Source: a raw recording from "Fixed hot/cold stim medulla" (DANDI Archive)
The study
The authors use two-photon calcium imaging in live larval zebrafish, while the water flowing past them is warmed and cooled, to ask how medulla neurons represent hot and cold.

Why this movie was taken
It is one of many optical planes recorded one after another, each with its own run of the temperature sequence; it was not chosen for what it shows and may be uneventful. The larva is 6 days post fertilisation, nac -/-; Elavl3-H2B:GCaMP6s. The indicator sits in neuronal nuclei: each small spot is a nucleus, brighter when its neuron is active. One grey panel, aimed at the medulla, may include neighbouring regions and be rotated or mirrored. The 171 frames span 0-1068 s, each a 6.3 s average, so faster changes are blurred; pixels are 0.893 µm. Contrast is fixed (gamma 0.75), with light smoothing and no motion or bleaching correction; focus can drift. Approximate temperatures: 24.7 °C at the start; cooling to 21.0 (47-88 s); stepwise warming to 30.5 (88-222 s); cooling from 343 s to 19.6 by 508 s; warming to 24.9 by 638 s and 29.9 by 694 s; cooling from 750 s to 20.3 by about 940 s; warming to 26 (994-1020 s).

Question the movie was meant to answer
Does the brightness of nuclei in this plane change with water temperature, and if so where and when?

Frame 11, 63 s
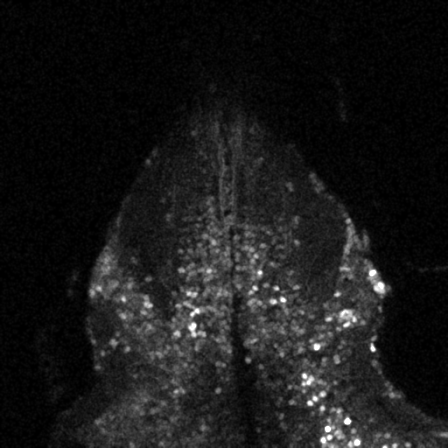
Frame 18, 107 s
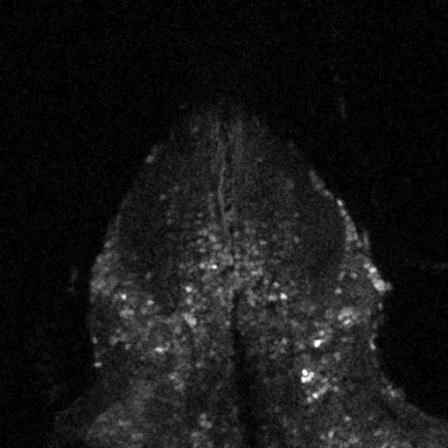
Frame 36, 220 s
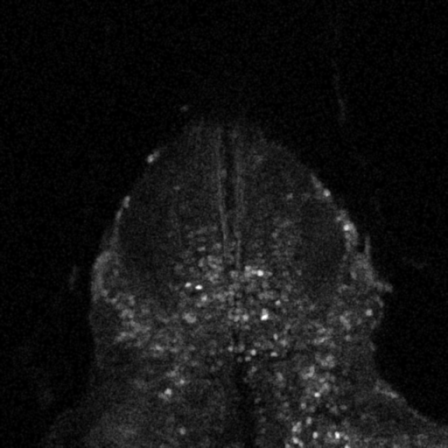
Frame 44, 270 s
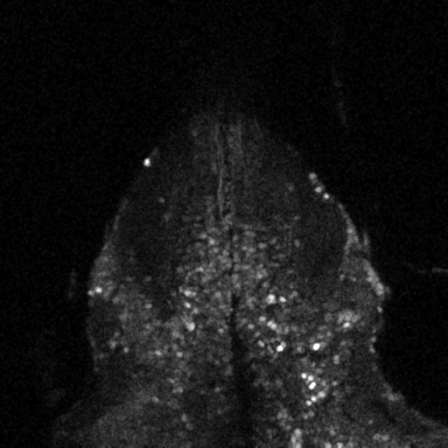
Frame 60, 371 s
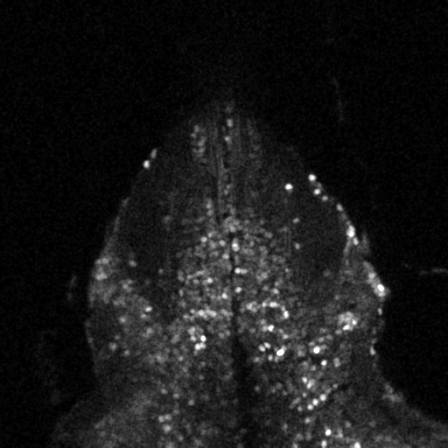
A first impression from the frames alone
The same few neurons appear in all three cooling episodes. Seen: three nuclei light up at 63-88 s, with two side by side and one slightly nearer the taper. Nuclei in almost exactly the same arrangement relative to the cleft and compact flank group are bright at 911 s. They form part of the longer row at 427-515 s and 942-974 s. Between cold episodes, at open-cleft depth (302-333, 609-635 s), most of these places are dim. The notes treated the first-cooling cells and the later rows mostly as separate candidates with 'similar places'. The matching arrangement suggests one identifiable core of cold-driven neurons, with more row cells added during stronger or longer cooling. Inference: a small, reproducible cold ensemble is a stronger result than general brightening of the plane.

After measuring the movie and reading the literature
Same hindbrain cells light up at each cooling
In one plane of one larval zebrafish hindbrain, three individual neurons brightened each of the three times the water was cooled, but they are three of about 22 such cells scattered on both sides rather than a small special core, and many other cells joined only in the later coolings.

Two needed tests could not be run: registration to a z-stack and matching to homologous cells in other fish. No swimming record exists. With that said, cooling switches on the same three of 3 named hindbrain neurons in 3 of 3 coolings, in one plane of one fish.

The serious threat was focus. The tissue jumps whenever the water warms: frames at 160-250 s look like the next recorded plane (correlation up to 0.84), whereas open-cleft frames match it at 0.20-0.36. I therefore compared only open-cleft frames, which include 30 °C, 24.6 °C and 29.9 °C. Centroids agree within about half a pixel. Cell A goes from 180 in the first cooling to 112 at 30 °C, 199 in the second, 18 on rewarming and 177-205 in the third; a neighbour stays at 72-105. Temperature correlations survive two depth indices, one blind to bright nuclei. Averaging to 6.3 s per frame cannot create a single-nucleus match; it hides fast events. The single optical section could mislead through depth, and display saturation flattens the peaks.

The count deflates the claim. The trio belongs to 22 of 401 nuclei brighter in every cooling than in every warm window, on both sides; other window groupings give at most 1. The three are not a unit: A turns on near 28 °C in the second cooling, B and C near 25 °C, and the order changes in the third. Against a pure cold label, A fires at 30 °C and B at 26 °C near the end.

Adding cells with stronger cooling is half right. Of 34 first-cooling nuclei, 29 recur in the second and 24 in the third. But at the same 21-23 °C, 33, 110 and 37 nuclei respond in coolings 1, 2 and 3, and 25 are strong in the second but silent in the first, against 1 the other way. Two other planes of this fish show the same asymmetry (26 v 1; 14 v 4). The second cooling's frames match the first's depth slightly less well (0.78 v 0.84), but the third's are close (0.81 v 0.78) and give only 37. Present temperature does not set the response. Prior heat, rate, order or behavioural state could; this is inference.

The class repeats with depth matching in 2 of 4 other movies, both from this fish; the other two fish lacked depth-matched warm frames.

No source paper was found. The nearest print result is a hindbrain calcium surge during far deeper cooling (PMC8996001). Cold-responsive medulla neurons are what the dataset was made to find, so the result is sound but expected; the history-dependent recruitment is worth following.

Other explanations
1. Different nuclei brought into one place by focus change (about 4%). For: the plane moves by roughly one plane step with warming. Against: open-cleft frames only, positions within 0.5 px, A 18 on rewarming at the same depth index as cooling 1 (0.57 vs 0.56), flat R1.
2. Sub-step drift inside the open-cleft state as sole cause (about 4%). For: trace-depth correlations from -0.1 to -0.7. Against: partial temperature correlations -0.51 to -0.95 with an index that clips bright nuclei and the same 22 nuclei count after matching. True sub-micron depth was not measured; no z-stack was available.
3. GCaMP brighter in the cold (under 3%). Against: R1 flat; A 191 at 24.7 °C while cooling but 19 after rewarming to 24-25.7 °C.
4. Swimming or arousal triggered by cooling (perhaps 25%, not exclusive). For: whole-field surge at 50-57 s and sharp peaks near 515, 950 and 980 s. No behaviour record; cannot be tested.
5. Other activity mixed in (likely, as an addition). For: B at 26 °C at the end, A up to about 160 in the 30 °C hold and down to 13 at 342 s.

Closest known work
Nearest: PMC8996001 (opened at passages). Nuclear GCaMP6s larvae at 5-7 dpf; gradual cooling toward 11 °C gave a surge of calcium in pretectum and hindbrain. Same: cooling raises nuclear calcium signal in larval hindbrain. Differs: anaesthetic-range cold, visual-motor question, surge read as potentially harmful. Left as new relative to the passages read: identified nuclei repeating across three mild coolings, with more nuclei recruited in the second cooling at matched temperature.
PMC13121368 (opened at passages): brain-wide activity mapping with acoustic stimuli; cites Palieri et al. 2024 for preoptic temperature navigation; no cold-response data in the passages read.
PMC5025543 (opened at passages): heat and cold as stressors, behaviour and cortisol; no imaging in the passages read.
PMC12633415 (opened at passages): heat aversion and trpa1b sensory neurons, not hindbrain cold cells.
PMC13742151 (not opened; abstract): cold-responsive parabrachial neurons in mice.
Recalled, not tested: Haesemeyer and colleagues on heat-evoked swimming circuits in larval zebrafish.

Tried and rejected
All-frame comparisons: rejected because the plane changes with temperature. Unmatched counts in the other fish: withdrawn as support, because depth-matched warm frames do not exist there. Automatic traces for R2, R3 and D: nearest-seed matching merged or mislocated them, so hand-placed discs were used. 'Cold brightens GCaMP everywhere' and 'different nuclei at the same place': tested, rejected. Plane 14 as a view of the same cells: it matches plane 13 only in the latter's warm, displaced state. Not run: registration to a z-stack, atlas homology, behaviour; none available. The plane-0 movie was not opened.

